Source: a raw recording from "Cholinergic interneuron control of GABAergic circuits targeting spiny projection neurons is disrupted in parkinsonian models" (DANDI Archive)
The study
The authors compare striatal circuits in healthy mice and Parkinson's-model mice, asking how cholinergic interneurons act, through acetylcholine, on GABAergic interneurons that regulate spiny projection neurons.

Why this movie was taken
It is one of many repeated trials, collected to measure electrically evoked acetylcholine release in control and model mice. It was not chosen for what it shows and may be uneventful. This is a control mouse (C57BL/6 male; mouse 3, slice 1, field 2, trial 1). A live 280 µm sagittal slice is imaged by two-photon in striatum. GRAB-ACh3.0 is a membrane sensor that brightens when it binds extracellular acetylcholine. Left: fluorescence, fixed linear contrast. Right: dF/F against the 3 s before the pulse, -20% (black) to +150% (white). The field is a disc 50 µm across (0.13 µm per displayed pixel); black corners and central dot are unscanned. The clip runs 0 to 8.323 s, 163 frames, about 0.05 s apart. One electrical pulse is logged at 4.95 s, from a bipolar electrode outside the field. Frames are smoothed over time (1-2-1) and space, more on the right, where dim pixels are damped; fine flicker is photon noise. Motion and bleaching are uncorrected. No structures are labelled.

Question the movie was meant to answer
Does sensor fluorescence change around the pulse and, if so, when, where and for how long?

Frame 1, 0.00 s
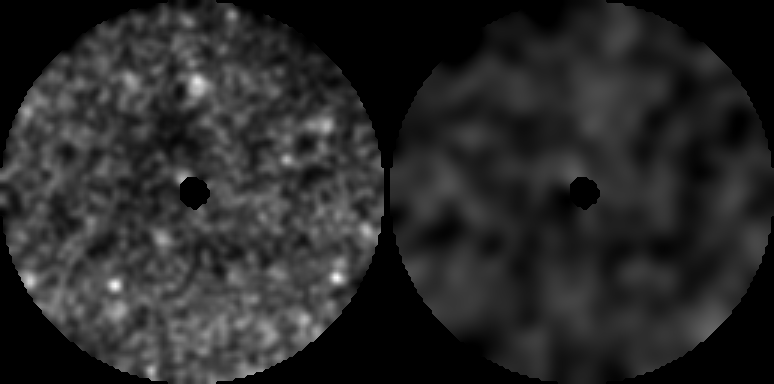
Striatal neuropil in this slice carries acetylcholine from cholinergic interneurons, which make up only a percent or two of striatal neurons but send out extremely dense axonal arbors. In other work these cells fire spontaneously in slices, their varicosities release acetylcholine onto muscarinic and nicotinic receptors, acetylcholinesterase clears it rapidly, and M2/M4 autoreceptors restrain further release. Through nicotinic receptors, acetylcholine can excite GABAergic interneurons that in turn inhibit spiny projection neurons, the circuit the study compares between healthy and Parkinson's-model mice.

GRAB-ACh3.0, built on a muscarinic M3 receptor scaffold, sits in cell membranes and reports acetylcholine in the space outside them. The single pulse at 4.95 s should depolarise cholinergic axons directly and perhaps recruit them through other inputs; the sensor will report the resulting rise and fall, blurred by its own binding kinetics.

For now the tissue is unstimulated. Sensor-bearing membranes form a fine, fairly continuous mesh, as expected of packed thin processes, with a few brighter puncta and dim gaps that may be unlabelled cell bodies or fibres. dF/F lies close to baseline everywhere, and its faint patches are within photon noise, so no local release stands out. Tonic acetylcholine may still be present, because dF/F hides a steady level.

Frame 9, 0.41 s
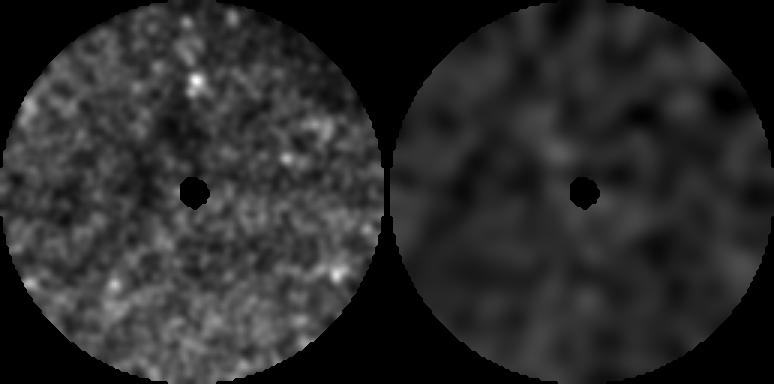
Acetylcholine around these processes shows no detectable change over this first 0.4 s. The sensor's dF/F stays near baseline, and its weak patches, including one beside the unscanned centre, move or vanish between frames about 0.05 s apart, as photon noise does. A release site would be expected to brighten in place and then fade over several frames.

The brightest puncta keep their positions while their intensity flickers, so they are probably sensor-rich membrane rather than sites of repeated release.

Quiet here does not mean the cholinergic axons are silent. In other slice work these interneurons fire spontaneously at a few spikes per second. If cells with overlapping arbors fire out of step, acetylcholinesterase could keep each small release brief and local, leaving a tone too steady or too weak for this sensor to resolve. What can be excluded is a large, synchronous release across the field.

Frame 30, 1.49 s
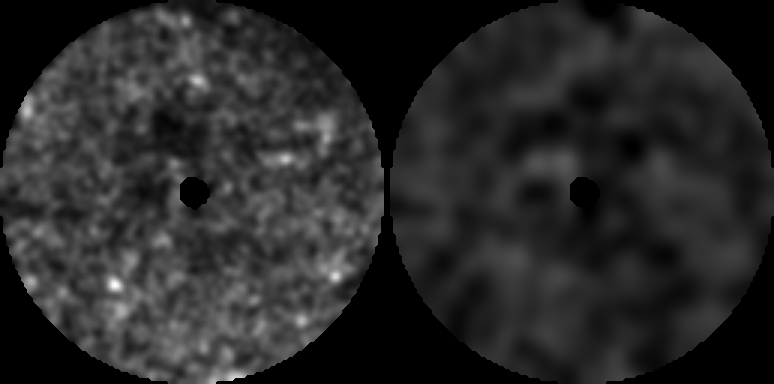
Acetylcholine shows no transient through 1.49 s, so the cholinergic axons produce no large synchronous release. The faint patch beside the unscanned centre at 1.49 s has no build-up in the preceding frames, and dark patches of similar size come and go nearby, so it does not qualify as a release event.

Averaged over the field, fluorescence is not quite steady. It starts 5 to 7% above the later dF/F baseline and slides down to about 3% above it by 1.2 s. A smooth, field-wide decline of this kind is probably bleaching, but a slow fall in cholinergic tone would look the same, and this recording cannot separate the two.

Some of the anatomy is now more credible because it persists. The dim gap above the centre, several micrometres wide, stays in place and is probably part of an unlabelled cell body or a fibre bundle. A small, broken loop of brighter membrane to one side recurs and could be the outline of a sensor-expressing process or a small cell profile. Neither shows a sustained change in brightness.

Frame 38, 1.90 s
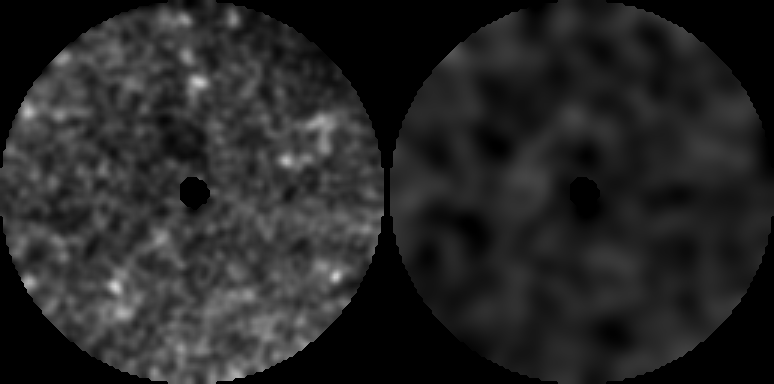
The cholinergic axons still produce no detectable acetylcholine transient, and the neuropil stays at rest through 1.90 s. The weak patch noted beside the unscanned centre at 1.49 s changes shape within a frame and has broken up by about 1.70 s. Temporal smoothing spreads noise across neighbouring frames, so that brief carry-over is not evidence of release. In other work, GRAB-ACh3.0 lets go of acetylcholine over hundreds of milliseconds or more, so a real local release should leave a glow that fades in one place.

The punctum above the dim gap and parts of the broken loop look brighter around 1.64 to 1.70 s and then weaken, but dF/F shows no matching rise there. These small sensor-rich membranes are probably showing photon noise, perhaps with slight focus movement. Any spontaneous firing in this period is too small, too local or too asynchronous for the sensor to resolve.

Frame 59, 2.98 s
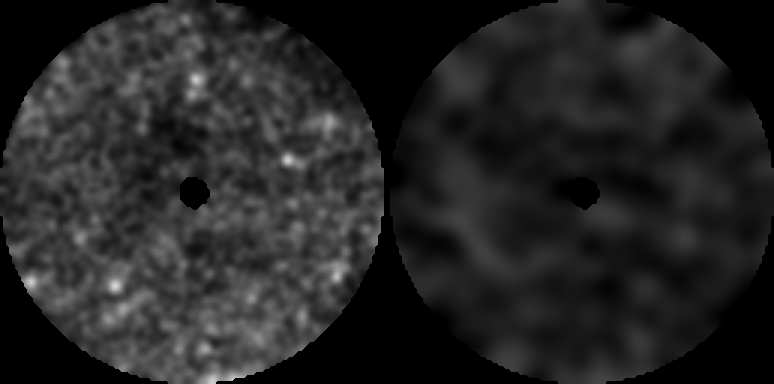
Acetylcholine stays at its resting level through 2.98 s, with no release the sensor can resolve. The strongest dF/F patches, one near the broken loop at 2.06 s and one just above the unscanned centre at 2.47 s, are gone by the next view 0.15 to 0.2 s later. Neither leaves the fading glow expected as the sensor unbinds. This stretch falls almost entirely within the dF/F baseline window, so its average is near zero by construction. Only a transient standing out from the rest would reveal release, and none does.

The broken loop recurs, with brighter membrane partly surrounding a dimmer interior several micrometres across at 2.47 to 2.77 s. This modestly favours a section through a small cell body or thick dendrite, with sensor on its surface membrane, although neighbouring processes could form the same pattern. Its outline is weaker at 2.98 s, with no matching dF/F change, so photon noise or slight focus movement is more likely than a change in acetylcholine.

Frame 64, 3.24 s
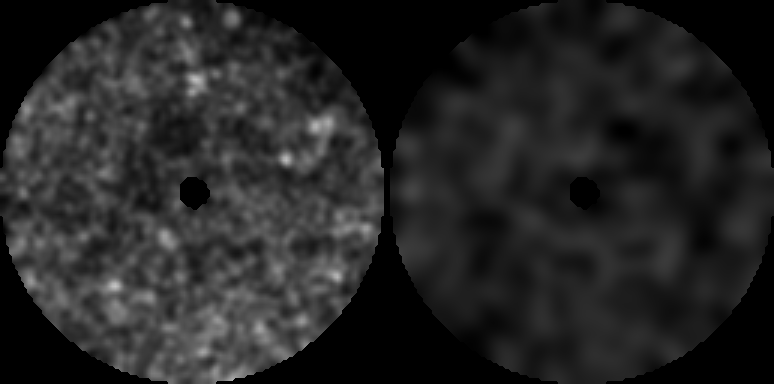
Cholinergic axons still release no acetylcholine that the sensor can resolve, and the neuropil remains at rest through 3.24 s. The closest candidate is a faint, elongated dF/F rise along the edge of the dim gap at 3.08 to 3.13 s. It has largely broken up by 3.19 s, too soon for the slow fade expected of GRAB-ACh3.0, and temporal smoothing alone can carry noise across two or three frames. Its position beside dim tissue, where few photons make dF/F less reliable, also favours noise or a slight shift of the gap's edge over release along a single axon.

The broken loop becomes clearer again from 3.08 s, after weakening at 2.98 s, without a matching local dF/F rise. Its return in the same place supports a stable membrane profile, though whether it belongs to one cell or to neighbouring processes remains open.

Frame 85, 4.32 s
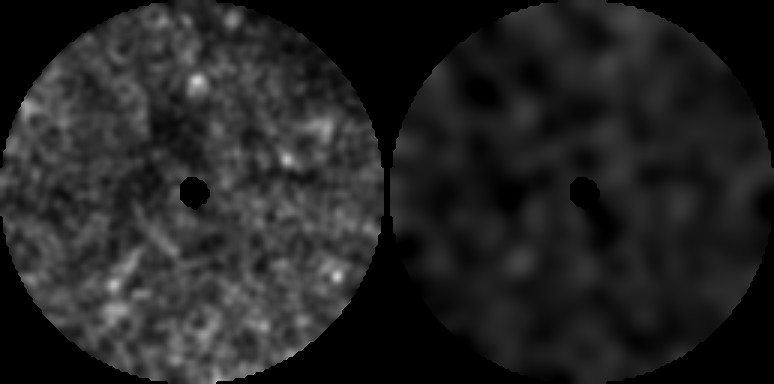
Cholinergic axons still release no acetylcholine that the sensor can resolve, and the neuropil stays at rest through 4.32 s. The strongest dF/F patch, near the edge of the field at 3.60 s, is absent at 3.80 s, and the faint streak beside the unscanned centre at 4.11 s is gone by 4.32 s. Neither leaves the slow fade expected of this sensor. This stretch also lies within the dF/F baseline window, so only a transient could stand out.

At 4.32 s, two thin, straight streaks of sensor-bearing membrane appear below the centre, one running to a persistent bright punctum. They may be short lengths of dendrite or axon lying in the focal plane; the other coincides with a small bright spot seen at 3.24 and 4.11 s, which slightly favours real structure over chance noise. A weak dF/F patch overlaps the streak near the punctum, but it is no stronger than patches elsewhere, so slight focus movement or noise explains it as well as local acetylcholine would.

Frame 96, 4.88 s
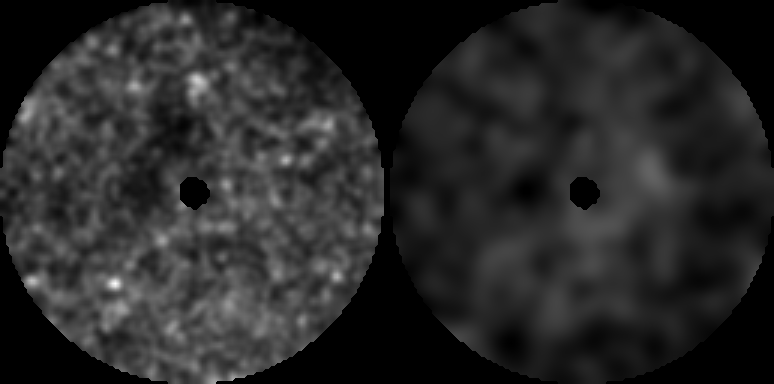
Cholinergic axons show no resolvable acetylcholine release through 4.78 s, with the sensor's dF/F patches still shifting from view to view. At 4.88 s, dF/F is modestly higher through the central neuropil, about 17% closest to the unscanned centre and unchanged toward the rim, with one brighter patch between the centre and the broken loop. This rise is broader and more coherent than the earlier isolated patches.

It precedes the logged pulse by about 0.07 s, so it should not be read as acetylcholine released before stimulation. The 1-2-1 temporal smoothing mixes in the next frame, whose scan probably includes the pulse, so this is most likely the first trace of evoked release carried backwards. The same centre-first rise occurs at the same frame in another trial of this field and in a different control mouse. A pattern tied to the scan rather than to the tissue suggests that each frame is read from the rim inward and that the pulse fell partway through one. Spontaneous release is therefore unlikely, and the central position of the rise says nothing about where the axons release.

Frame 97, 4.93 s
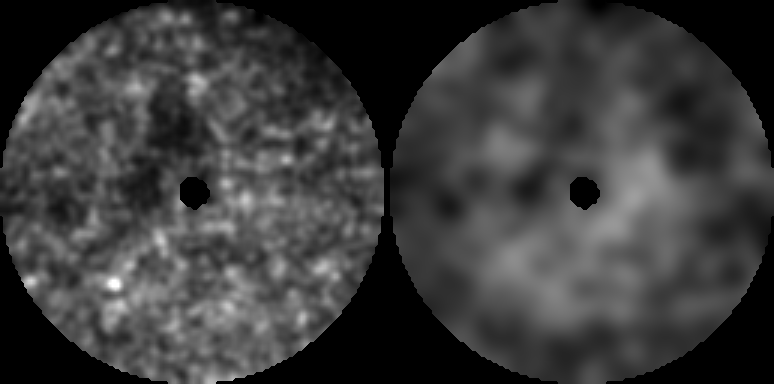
Cholinergic axons are now releasing acetylcholine across much of the neuropil. By 4.93 s the sensor's dF/F averages about 29%, well above any pre-pulse patch, and raw fluorescence brightens in the same tissue. Because this builds on the weak rise at 4.88 s, that earlier signal was probably the evoked response carried back by temporal smoothing.

The signal is near 50% around the unscanned centre and under 20% toward the rim, but this should not be read as acetylcholine spreading outward. Other trials and another control mouse show the same centre-first order, so the rim was probably scanned just before the pulse and the centre just after it. A rise spanning many micrometres together fits near-synchronous release from many varicosities of overlapping arbors, with acetylcholine diffusing between them; single sites are too finely spaced to resolve here.

Within the central tissue the gain is uneven, strongest beside and below the centre on the side of the broken loop and weaker on the opposite, dimmer side. The dim gap stays dark, as expected where little sensor-bearing membrane lies. Direct axonal excitation probably starts the release, but recruited inputs cannot be excluded.

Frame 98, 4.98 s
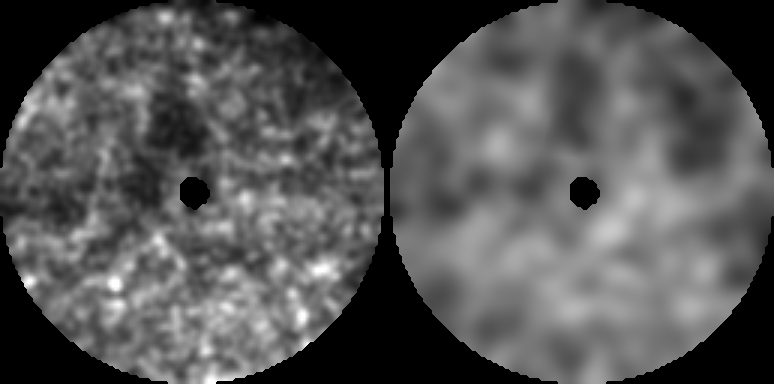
Acetylcholine is still rising in the sensor's readout, and the response now reaches almost the whole field. Between 4.93 and 4.98 s mean dF/F doubles from about 29 to 59%. The outer tissue jumps from under 20% to about 50%, so most of its earlier weakness came from being scanned before the pulse rather than from a lack of acetylcholine. The response is strongest beside and below the unscanned centre.

Release from the cholinergic axons themselves probably lasts only milliseconds. The continuing rise more likely reflects acetylcholine spreading through the extracellular space and sensor binding, stretched by temporal smoothing.

The broken loop responds least. It is one of the brightest structures at rest, yet it gains far less than its neighbours, so its signal is not limited by too little fluorescence. Part of it may come from sensor held inside the cell, where extracellular acetylcholine cannot reach, or from other fluorescence. The dim gap also looks weak, partly because dim pixels are damped. The strongest patches may mark denser release or more responsive membrane, and this frame cannot separate the two.

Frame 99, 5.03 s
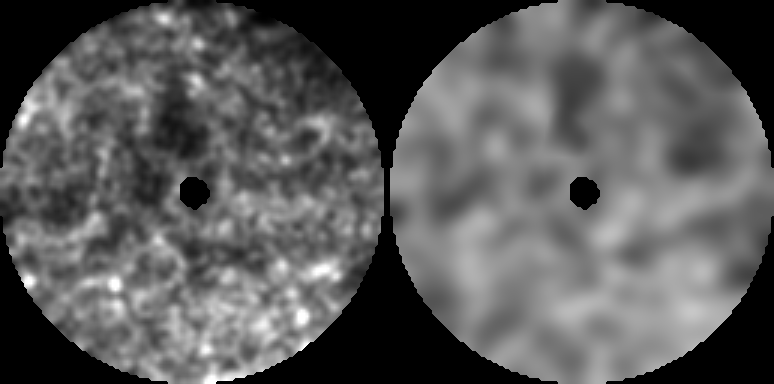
Acetylcholine stays high across the neuropil, and the sensor reaches its peak here, at about 66% dF/F on average. Between 4.98 and 5.03 s the rise has slowed sharply. Tissue around the unscanned centre already dips slightly, while the whole outer zone gains another 10% or so and draws level with it. That catch-up is expected if the rim is scanned earlier in each frame and smoothing is still filling in its response, so it need not mean acetylcholine diffusing outward.

Synchronous release from the cholinergic axons is probably over, with sensor binding now roughly balanced by unbinding as acetylcholinesterase clears the transmitter. A glow that outlasts the pulse does not by itself mean continued release, because the sensor must unbind before it dims.

A weakly responding zone persists over the lower side of the broken loop, and another lies around the dim gap. The loop's membrane is clearer again, and it is bright at rest, so sparse membrane does not explain its poor response. Sensor that extracellular acetylcholine cannot reach, for example inside a cell, is a better guess.

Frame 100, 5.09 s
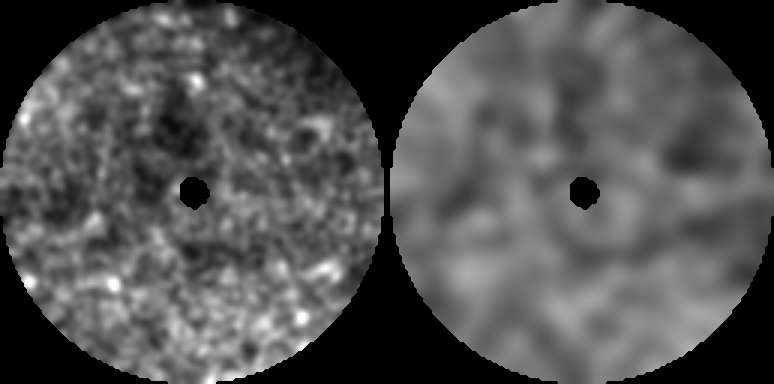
Acetylcholine has probably passed its peak, with clearance now outpacing any remaining release. Between 5.03 and 5.09 s, the sensor's mean dF/F falls from about 66 to 54%, a loss of nearly a fifth that spans most of the neuropil, yet it stays far above rest. The breadth of this dimming distinguishes it from the earlier shifting patches, although one frame step cannot establish a decay rate.

Acetylcholinesterase is probably removing transmitter throughout the tissue while the sensor unbinds, so free acetylcholine may already be lower than the remaining glow suggests. A fall starting so soon after the pulse argues against strong sustained release. Autoreceptor braking or a pause in cholinergic firing could contribute, but neither is needed to explain it.

The zone over the broken loop still responds weakly, while the neuropil just below it brightens about as much as the rest of the field. The shortfall therefore belongs to the loop itself, which supports a distinct structure whose signal responds poorly to extracellular acetylcholine. Finer patches keep rearranging and cannot be assigned to release sites.

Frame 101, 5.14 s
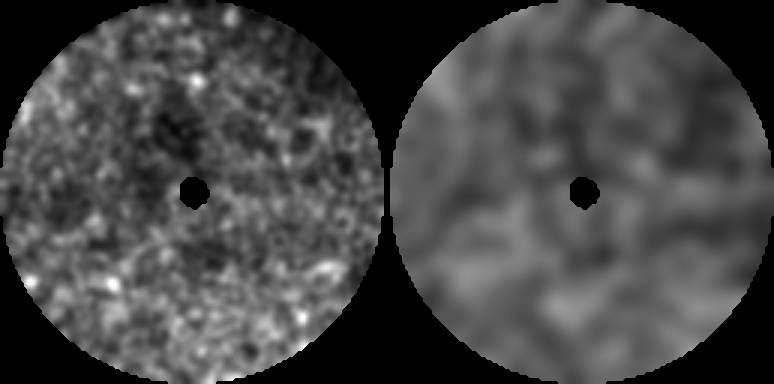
Acetylcholine clearance continues, and the decline is now clear across consecutive frames. From 5.09 to 5.14 s the sensor's mean dF/F drops from about 54 to 41%, including the tissue around the unscanned centre, but remains well above rest. Dimming across the whole field at once fits acetylcholinesterase acting locally throughout the tissue, with diffusion helping, better than transmitter draining toward one side. A sizeable drop this early suggests that sensor unbinding is already letting much of the fall in acetylcholine through, though photon noise and temporal smoothing make a time constant premature.

The tissue below the centre keeps the strongest signal, in a patch several micrometres wide present in both frames. It may hold more residual acetylcholine or more responsive membrane, but the two smoothed frames share raw data, so its persistence does not demonstrate continued release. The broken loop remains among the weakest responders even though its membrane is bright, so its signal is probably largely insensitive to the acetylcholine outside.

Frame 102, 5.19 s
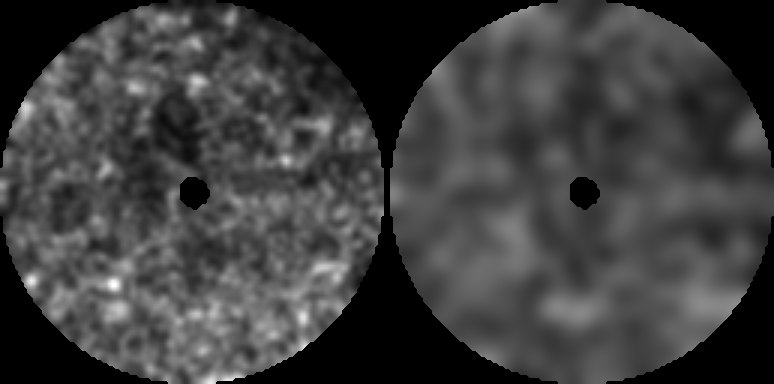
Acetylcholine is still being cleared, and about 0.24 s after the pulse the sensor's mean dF/F is down to about 31%, less than half its peak. Continued loss across the field fits acetylcholinesterase working throughout the tissue, with what remains reflecting sensor still bound as well as any residual transmitter. No second rise appears, so there is no sign of a delayed wave of release.

As the general glow fades, it becomes patchier. The patch below the centre hardly dims, and an elongated one beside the centre also outlasts its surroundings. The lower patch has now lasted three views, but in another trial of the same field that spot faded much more with its surroundings. A fixed difference in sensor or clearance there is therefore unlikely, and trial-to-trial variation or photon noise is enough to explain it. Prolonged release is not required.

The dim gap keeps its place, roughly 9 µm across. That size would suit part of an unlabelled cell body, though fibres could also leave such a gap; its outline changes from view to view are mostly photon noise.

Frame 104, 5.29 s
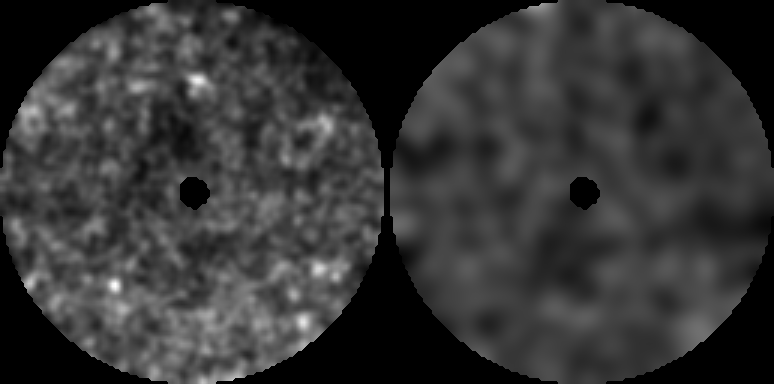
Acetylcholine continues to clear, and by 5.29 s, about 0.34 s after the pulse, mean dF/F is about 20%, roughly a third of its peak. It drops through most of the neuropil at both 5.24 and 5.29 s. The bound sensor is therefore unloading within a few hundred milliseconds, which means its unbinding cannot be slower than this fall. Acetylcholinesterase probably helps set the pace: in other striatal slices, a drug that inhibits the enzyme prolonged single-pulse GRAB-ACh3.0 signals without changing their peak (PMC13449880).

The patch below the centre holds through 5.24 s, then fades in place by 5.29 s, and the elongated one beside the centre also weakens. Both behave like lingering parts of the same evoked response rather than sites that keep releasing. A patch near the lower rim fades more slowly, but noise or more responsive membrane could account for that.

The broken loop again encloses a dim interior, supporting a stable membrane profile.

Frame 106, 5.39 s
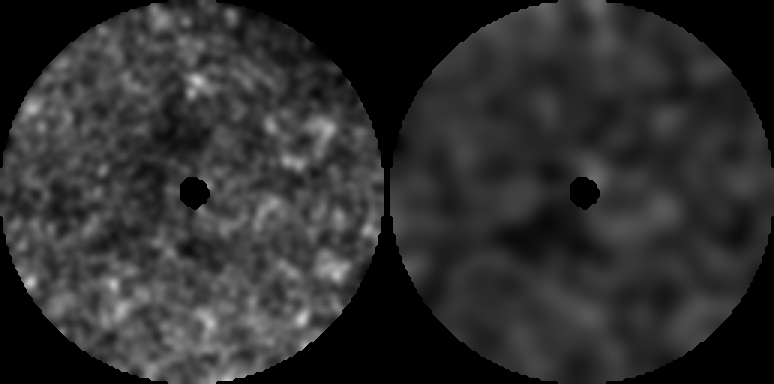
Acetylcholine is nearing its resting level, about 0.44 s after the pulse. Mean dF/F slips to about 15% at 5.34 s and 11% by 5.39 s. No single patch now stands out much from the pre-pulse mottling, but averaged over the field the signal is still clearly above rest, at about a sixth of its peak. Such a broad return fits acetylcholinesterase clearing the transmitter while the sensor unloads. It also argues against prolonged release from cholinergic axons at a level this sensor can detect.

Tissue just below and to one side of the centre darkens over the three views to around baseline or slightly below. A local dip in cholinergic tone, perhaps from a pause in firing, is conceivable, but shared raw frames, few photons or slight focus movement explain it as well. The small bright patch at the centre's edge is equally uncertain.

The broken loop keeps its membrane outline while the response fades, so its visibility does not depend on evoked acetylcholine.

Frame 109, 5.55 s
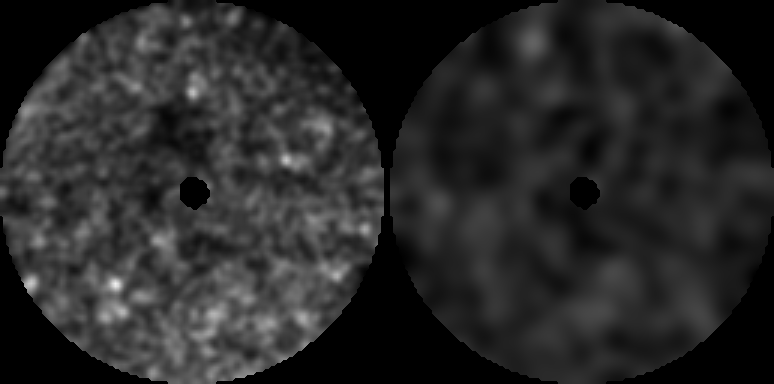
Acetylcholine is close to its resting level about 0.6 s after the pulse, but the sensor has not quite finished unloading. By 5.55 s dF/F across the neuropil looks like the pre-pulse mottling, yet the field average is still about 4% above baseline and some 6% above its level just before the pulse, roughly a tenth of the peak response. The decline has been getting shallower with each step, as expected when a shrinking pool of occupied sensors unloads. One pulse therefore produced a brief response, with no sign of continued or second release from the cholinergic axons.

The darkening below the centre has largely broken up by 5.50 s, making a local dip in tone less likely. New dark spots beside the dim gap last three views, but overlap raw frames and lie where photons are few, so they are weak evidence for a pause in cholinergic firing. The new patch near the upper rim is similarly uncertain.

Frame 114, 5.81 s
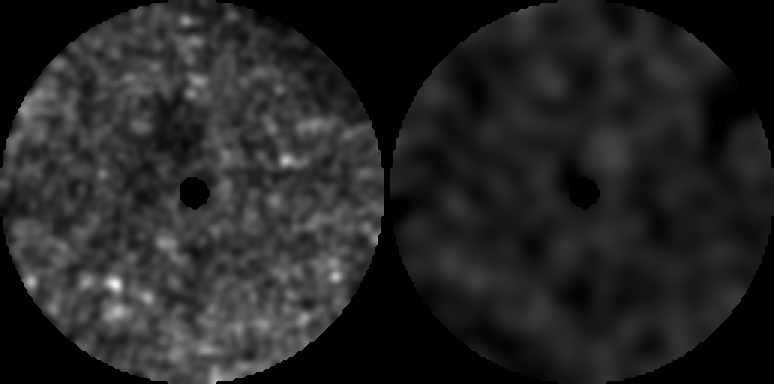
Acetylcholine settles to its resting level between about 0.6 and 0.86 s after the pulse, with no rebound or second release that the sensor can resolve. Field-averaged dF/F drains its last few percent, from about 4% at 5.55 s to about 1.5% by 5.65 s and zero by 5.81 s. Acetylcholinesterase has kept pace with whatever the cholinergic axons still release, and nearly all of the evoked sensor occupancy has unloaded. Any remaining tail, a percent or two, cannot be told from slow bleaching.

Two dark patches deepen at 5.65 s, one between the dim gap and the unscanned centre and one just below the broken loop, but both largely fade by 5.75 s. A pause in cholinergic firing would be expected to lower tone more broadly, since the arbors overlap, so noise in dim tissue is likelier. A pause too weak for this sensor remains possible.

The loop's outer arc weakens by 5.75 to 5.81 s and dF/F dips in the same place, which suggests a slight focus shift or photon noise rather than locally lower acetylcholine.

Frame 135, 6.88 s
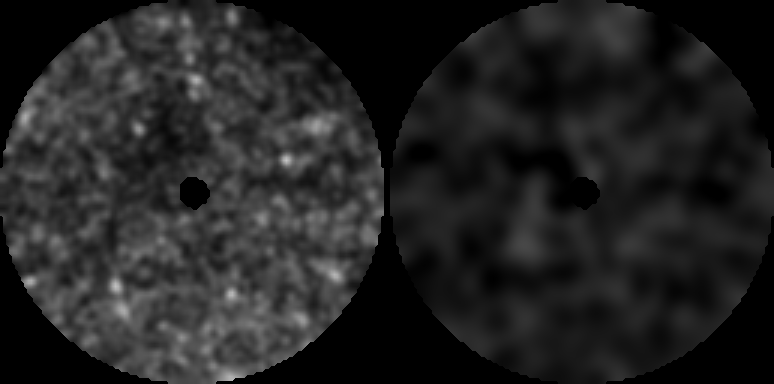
Acetylcholine is at rest to almost 2 s after the pulse, with no late release or sustained undershoot that the sensor can resolve. Field-averaged dF/F falls its last 2% or so by about 5.96 s, a second after the pulse, and then stays 2 to 3% below the baseline window. Fluorescence had already slid to about that level just before the pulse, so this looks like bleaching rather than acetylcholine falling below its resting tone. The cholinergic axons have probably settled back into whatever background firing they had.

The best candidate for spontaneous release is a weak dF/F patch above the unscanned centre, beside the dim gap, seen at 5.81 and 5.96 s. These views share no raw frames, but the patch shifts by a few micrometres and has lost its compact form by 6.17 s, so noise or a slight shift of the gap's edge remains likelier than a release site. The dark arc near the centre at 6.88 s is also too local to suggest a broad pause in firing.

The broken loop regains its arc and dim interior at 6.52 to 6.68 s without a matching dF/F rise, so its earlier weakening was probably noise or focus rather than lower acetylcholine.

